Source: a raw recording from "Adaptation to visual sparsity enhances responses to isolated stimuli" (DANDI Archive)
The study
The authors use two-photon microscopy to image genetically targeted neurons of the motion-vision pathways in living, head-fixed Drosophila viewing light and dark patterns. They ask how these neurons adapt to stimulus sparsity, that is, whether contrast changes are rare and isolated or dense.

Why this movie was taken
It is one of many recordings covering several cell types of the ON (brightening) and OFF (darkening) pathways; nobody chose it for what it shows. It films Mi1, ON-pathway medulla cells, expressing GCaMP6f (brighter = more calcium; genotype +;UASGC6f;R19F01) in a 2-7 day old female, in one optic lobe plane. Top: fluorescence. Bottom: change from each pixel's median in this clip (grey none, white brighter, black dimmer). The clip is one minute, starting 0.5 min into a 15 min recording; 195 frames, each averaging 4 raw frames, about 0.31 s apart at the stated 13 frames/s (the file also carries a conflicting rate of 3). Background was subtracted and the image smoothed; bleaching was not corrected. Speckle is photon noise, paired black and white edges may be tissue motion, and faint stripes stray stimulus light. Stimulus identity and times, and scale, are not recorded.

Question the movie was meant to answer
Does calcium in Mi1 neurons change while the fly views visual stimuli, and if so when, where and in which direction?

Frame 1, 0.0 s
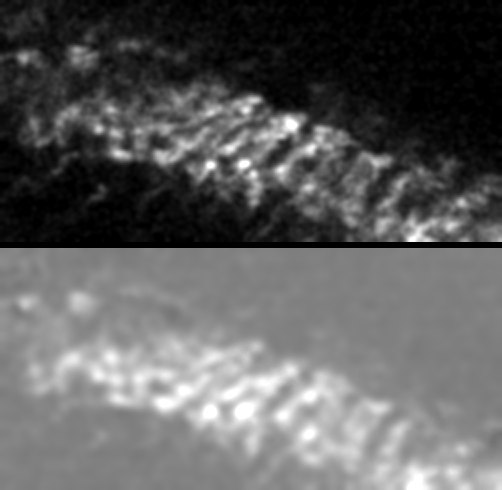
Mi1 neurons are columnar cells of the fly medulla, about one per column, so neighbouring cells sample neighbouring points in visual space. In other work, light reduces glutamate release from the lamina neuron L1. Because glutamate inhibits Mi1 through chloride channels, this relief helps depolarize Mi1, calcium enters, and its cholinergic terminals excite T4, the first direction-selective cells of the ON pathway. The experiment asks how such cells adjust when contrast changes are sparse or dense, and GCaMP6f reports the calcium side of that response.

Here the processes of many Mi1 cells form a band of slanted, roughly parallel strands with brighter swellings, probably neurites and synaptic varicosities in one medulla layer. Fainter patches outside the band may belong to another layer; the frame does not identify either.

Nearly the whole array sits above its one-minute median, most strongly at the swellings along one edge of the band. The excess is shared across columns and has few dark partners, so tissue shift alone is an unlikely cause. Widespread brightening could have raised calcium together in these cells, but a later decline through bleaching would also make the first frame look high. Whether the signal falls quickly and returns will help separate these.

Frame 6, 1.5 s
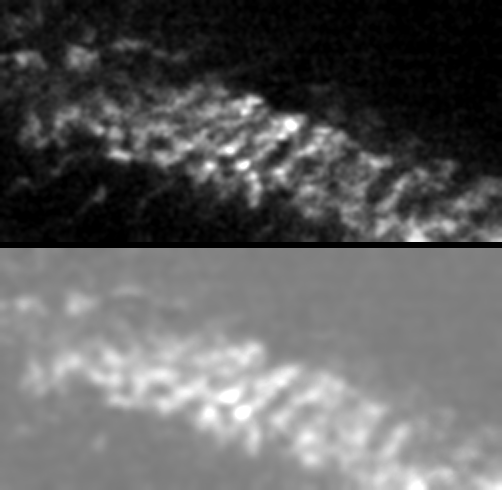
The Mi1 array holds its raised calcium signal for the whole 1.5 s. Processes across the band stay above their one-minute median, with at most a slight softening along the strands. Of the two strongest swellings at the band's edge, one ends weaker, but such swellings flicker from frame to frame and neighbours do not follow in sequence, so I see no separate response or wave crossing the columns.

This persistence counts against the tail of one brief flash. In other neurons GCaMP6f signals from short calcium events fade largely within about a second, so an unsupported transient should have dropped clearly here. Either calcium entry is being sustained, perhaps because the cells remain depolarized by steady or repeated light, or the resting fluorescence is simply higher early in the clip and bleaches slowly. The frames do not yet decide; a rapid, shared drop would favour calcium.

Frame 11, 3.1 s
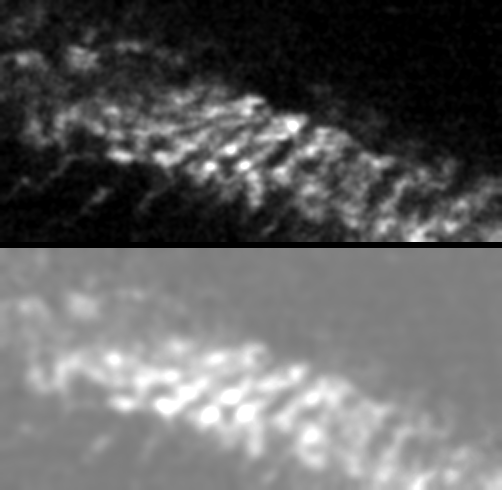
The Mi1 array takes on additional calcium at the end of this interval. The shared signal sags a little until about 2.5 s, then climbs over the next two frames to its highest level so far, roughly a tenth above where it stood. The rise covers the band's middle and adjoining part, strongest in swellings along its lower edge, while the far lower end gains almost nothing. It is not quite simultaneous: the columns nearest the outlying patches are already up at 2.8 s and the middle follows at 3.1 s, a lag close to the frame interval and so only suggestive.

Bleaching cannot make fluorescence recover, so it cannot explain this upturn, though it may still contribute to the high early baseline. Renewed depolarization by a brightening across part of the visual field would fit, with calcium entering and collecting at presumed synaptic varicosities, but stimulus timing is unknown. Thin neurites below the band become clearer too, as they should if they belong to the same cells and share the calcium rise. The tissue barely shifts sideways; a small focus change cannot be excluded, but it should not spare the far end.

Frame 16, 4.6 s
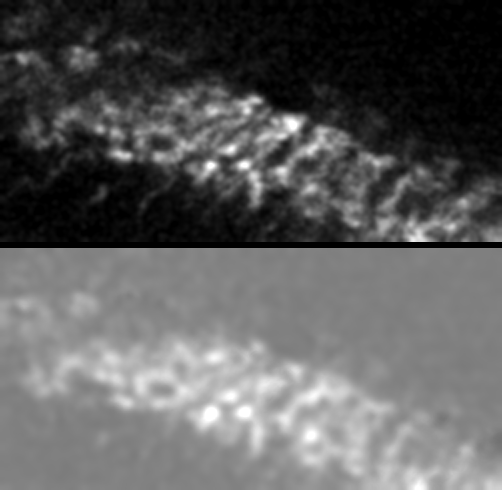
The Mi1 array gives back the calcium it had just gained. The signal is still high at 3.4 s, falls across many columns together by 3.7 to 4.0 s, then changes little before softening slightly at 4.6 s. The loss is largest in the band's middle and the adjoining part that had risen, where one strong swelling along the lower edge fades into its surroundings. Two neighbouring swellings remain bright, and nearly the whole band stays above its median.

A rise and fall within about a second suits a brief depolarization, with calcium then pumped out or buffered and GCaMP6f releasing it; bleaching cannot produce this shape. So a modest transient, about a tenth of the total signal, rode on a raised baseline whose origin (sustained drive or later bleaching) stays open. Thin neurites below dim in step with the band, as expected if they are processes of the same cells losing calcium; that they follow does not itself point to focus, and the far end again holds its level. Without stimulus times, I cannot call this an ON response.

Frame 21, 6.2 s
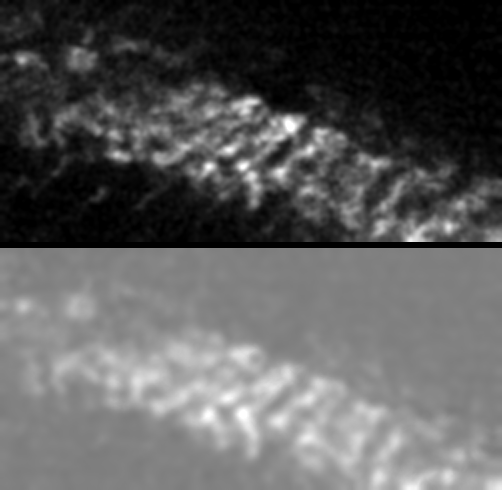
The Mi1 array settles toward a slightly lower calcium level, with no new clear transient. The shared signal softens from 4.6 to about 5.2 s, most evidently through the upper half of the band's middle, then stays nearly level; a faint firming of the slanted strands by 6.2 s is no larger than the flicker between frames. The two strong swellings on the lower edge lose some of their excess by 4.9 s but remain among the brightest sites, as expected if calcium concentrates at presumed varicosities.

Thin neurites below the band stay traceable while the band softens, so a large focus shift is unlikely. The small decline could be the end of calcium clearance after the earlier rise, weakening visual drive, or bleaching. Nearly every column still exceeds its median after 6 s, too long for one brief response's tail, so the raised baseline remains either sustained drive or higher early fluorescence.

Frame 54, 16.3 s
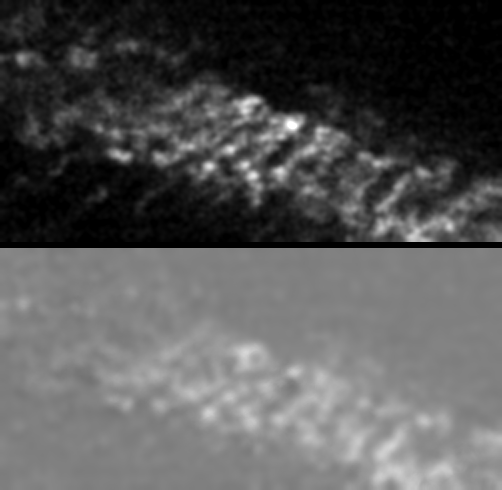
The Mi1 array loses its raised calcium while two brief transients cross it in opposite directions. The shared excess ebbs until about 8.6 s. Columns between the middle and far end then brighten at 8.9 to 9.2 s, and the middle and those nearest the outlying patches peak by 9.5 s. The signal falls steadily from about 10 s and is near the median through the middle by 13 s, while the far lower end hardly falls at all. At 15.4 s the patch-side and middle columns rise first, especially in lower-edge swellings; the columns farther along join at 15.7 s, about 0.3 s later. The second transient adds nearly half of the preceding signal, and by 16.3 s the first group has dimmed.

Bleaching should have dimmed the far end too and cannot restore the signal, so much of the early plateau was probably sustained calcium, perhaps held up by visual drive that then ended. Because Mi1 columns map visual space, opposite orders of activation fit a brightening edge or bar passing one way and then the other, though two passes do not establish this and stimulus times are unknown. Paired bright and dark edges around 13.5 s are slight tissue shift, too local to explain the broad changes.

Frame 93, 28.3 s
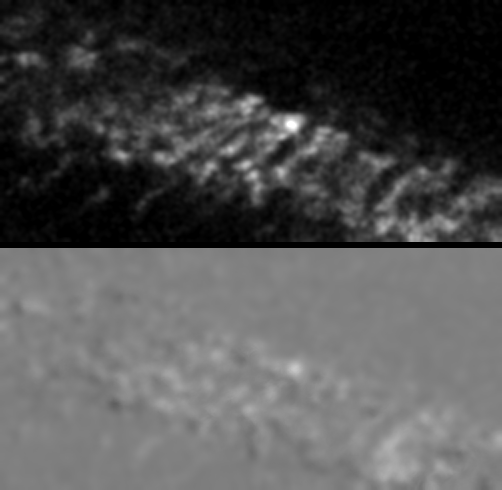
The Mi1 array cycles between brief calcium transients and a quiet state, and the order in which its columns fire reverses again. Calcium sags back to the median by about 20 s. At 21.5 s columns between the middle and far end rise first; the middle and patch-side columns peak at 21.8 s, gaining over half of their preceding signal, and most of it is gone by 22.8 s. Those columns lie up to a quarter below median from about 24 to 26.8 s. The next transient starts on the patch side at 27.4 s, spreads along the band by 27.7 s and is nearly over at 28.3 s. Such recovery shows that bleaching does not shape these events.

The reversal is seen in four successive transients now, about 6 s apart, so a fixed conduction delay between columns is unlikely; a brightening edge or bar passing back and forth over their receptive fields fits better. The far lower end fires no clear transient. It declines slowly until about 26 s, returns to near median by 26.8 s, and otherwise flickers by amounts I cannot separate from noise and small tissue shifts.

The trough may be rest between responses or, during darkening, renewed glutamatergic inhibition from L1; being below the clip median does not prove inhibition.

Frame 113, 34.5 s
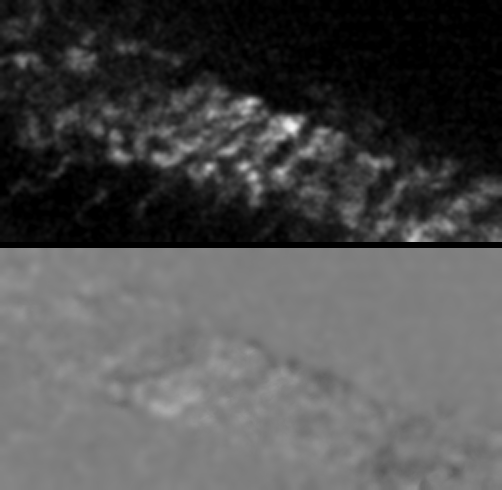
The Mi1 columns rest, then fire another transient that again reverses its order. The middle of the band loses its previous transient by 29.2 s and stays near the median until about 33.2 s, a higher resting level than the trough before that transient. Columns between the middle and far end begin to rise at 33.2 s, the middle is up at 33.5 s, and the patch-side columns and outlying patches peak at 33.8 s. The gain is about a quarter to a third of the preceding signal, smaller than the last two. By 34.5 s only a faint excess remains, mainly in lower-edge swellings on the patch side.

The far lower end does not take part. Its brightening at 31.4 s lasts a single frame and is about the size of its usual flicker, so I do not count it as a response.

Five successive transients, centred near 9.4, 15.6, 21.8, 27.6 and 33.8 s, have now alternated in direction at intervals of about 6 s. Local inputs firing at random would not keep that order; a brightening feature sweeping back and forth across the visual field would, although stimulus timing remains unknown.

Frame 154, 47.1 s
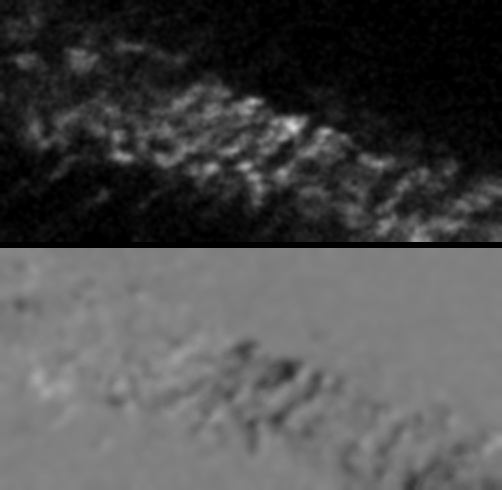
The Mi1 columns fire two strong transients out of deep calcium troughs, about 6 s apart and in opposite order. The middle falls to about a fifth below median by 36 s and stays there until 39.4 s. At 39.7 s the patch-side columns light up while the rest of the band is still dark; the middle peaks at 40.0 s, and columns toward the far end brighten weakly at 40.3 to 40.6 s. Calcium then drops again, with the middle a fifth to a third below median by 42.5 to 45.2 s while patch-side columns stay nearer theirs. The reverse pass begins at 45.5 s between the middle and far end, fills the middle at 45.8 s, and reaches the patch side at 46.2 s. By 47.1 s most of it is gone. The far lower end stays low throughout.

Swellings that were darkest in the trough become among the brightest at the peak, as expected if calcium swings most at presumed varicosities. Each transient adds roughly 60 to 90% of the trough signal, so the low level has not cost the cells their response. The trough could be continued calcium clearance or renewed L1 inhibition, which in other work lowers Mi1 calcium (PMC6079023), with some bleaching added. The alternating direction makes a visual sweep the best explanation; a whole-tissue shift would not travel column by column.

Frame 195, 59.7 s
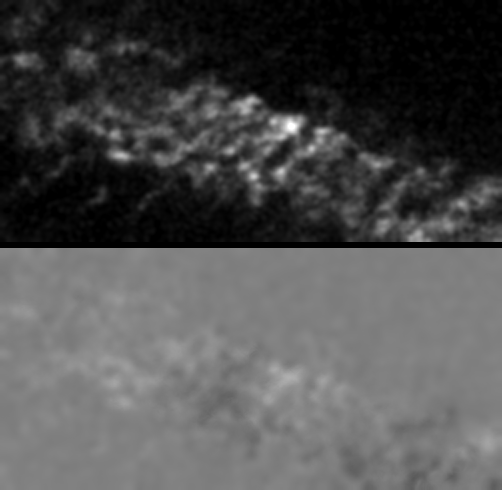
The Mi1 array sinks to its lowest calcium level, then two more transients cross it in opposite directions while the baseline climbs back. By 50.5 s the middle is 30 to 40% below median, and the far lower end is just as low. At 51.4 to 51.7 s patch-side columns rise first and the middle follows, with columns toward the far end only weakly up at 52.0 s. This adds more than half of the trough signal on the patch side but only just clears the median. The level then recovers slowly, the outlying patches by 56.6 s and the middle more gradually. At 57.8 s columns toward the far end lead; the middle and patch side peak at 58.2 s, and most of the excess is gone by 59.1 s, in line with brief calcium entry followed by clearance and GCaMP6f unbinding.

Far-end columns show no sharp response but drift up from about 35% below median at 54 s to near it at 59.7 s. Bleaching cannot produce that recovery, so part of the slow change is reversible; calcium, mean light or a small focus drift could each cause it.

Mi1 calcium therefore changes on two time scales: brief sweeps every 6 s, alternating in direction, probably an edge or bar moving back and forth, and a slow shared level of unknown cause. Without stimulus times the visual link remains inference.

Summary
Mi1 cells relay brightening to T4: in other work, light lowers L1 glutamate release, relieving inhibition so that Mi1 depolarizes and calcium enters. Here the array begins with calcium raised across all columns, and ten brief transients ride on a slowly changing level. They peak near 3.1, 9.3, 15.7, 21.8, 27.7, 33.8, 40.0, 46.2, 51.8 and 58.2 s, a 6.1 s rhythm present from the start, though the first two are partly hidden by the high baseline. Each lasts roughly 0.6 to 1.5 s and, from 15 s on, adds about 30 to 75% of the preceding signal. The order of firing reverses every time: one transient runs from the columns nearest the outlying patches toward the far end, the next runs back, taking about 0.1 to 0.4 s. The far lower end shows few clear transients. The slow level falls most between 10 and 13 s, 22 and 25 s, and 34 and 36 s, partly recovers by 29 s, is lowest near 50 s and climbs again by the end. Bleaching may add to the net fall but cannot produce the recoveries.

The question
Yes, Mi1 calcium changes, in both directions. It rises briefly about every 6 s in the middle and patch-side columns and falls back between, often below median. The clearest evidence is 15.1 against 15.4 and 15.7 s, 39.4 against 39.7 and 40.0 s, and 45.5 against 45.8 and 46.2 s, which also show the opposite directions of travel. Thin neurites and outlying patches share the transients, and tissue shifts are too small and local to cause them. The movie answers only partly: when, where and which direction are visible, but without stimulus times I cannot assign rises to brightening or troughs to darkening, and times depend on the stated frame rate. Below median does not prove inhibition.

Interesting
1. The transients sweep the retinotopic columns in alternating directions, ten out of ten, though the first lag is shorter than a frame. An edge or bar moving back and forth is the simplest explanation; a whole-tissue movement or an unpatterned internal rhythm would not predict it. A recording of Mi1 in another fly, with a roughly 2 s rhythm, shows almost no lag between columns, as full-field changes would give. Stimulus logs, or recording in darkness, would decide.

2. The level between transients drifts by tens of percent, down and up, also in far-end columns that hardly fire, while strong transients still rise from the troughs. Mean light, adaptation, inhibition or slight focus drift could contribute; I am sure of the drift, not of its cause. In other work activating L1 lowers Mi1 calcium (PMC6079023), but Mi1 keeps its ON responses when GluClα is lost only in Mi1 and loses them when it is lost everywhere (PMC6845231), so removing it from Mi1 alone may show little. Controlled luminance steps with a calcium-insensitive fluorophore, then a whole-animal GluClα mutant, would test it.

3. The far end stays largely out of the sweeps. Its receptive fields may lie beyond the stimulus, or its signal may be too noisy. Mapping each column's receptive field would decide.

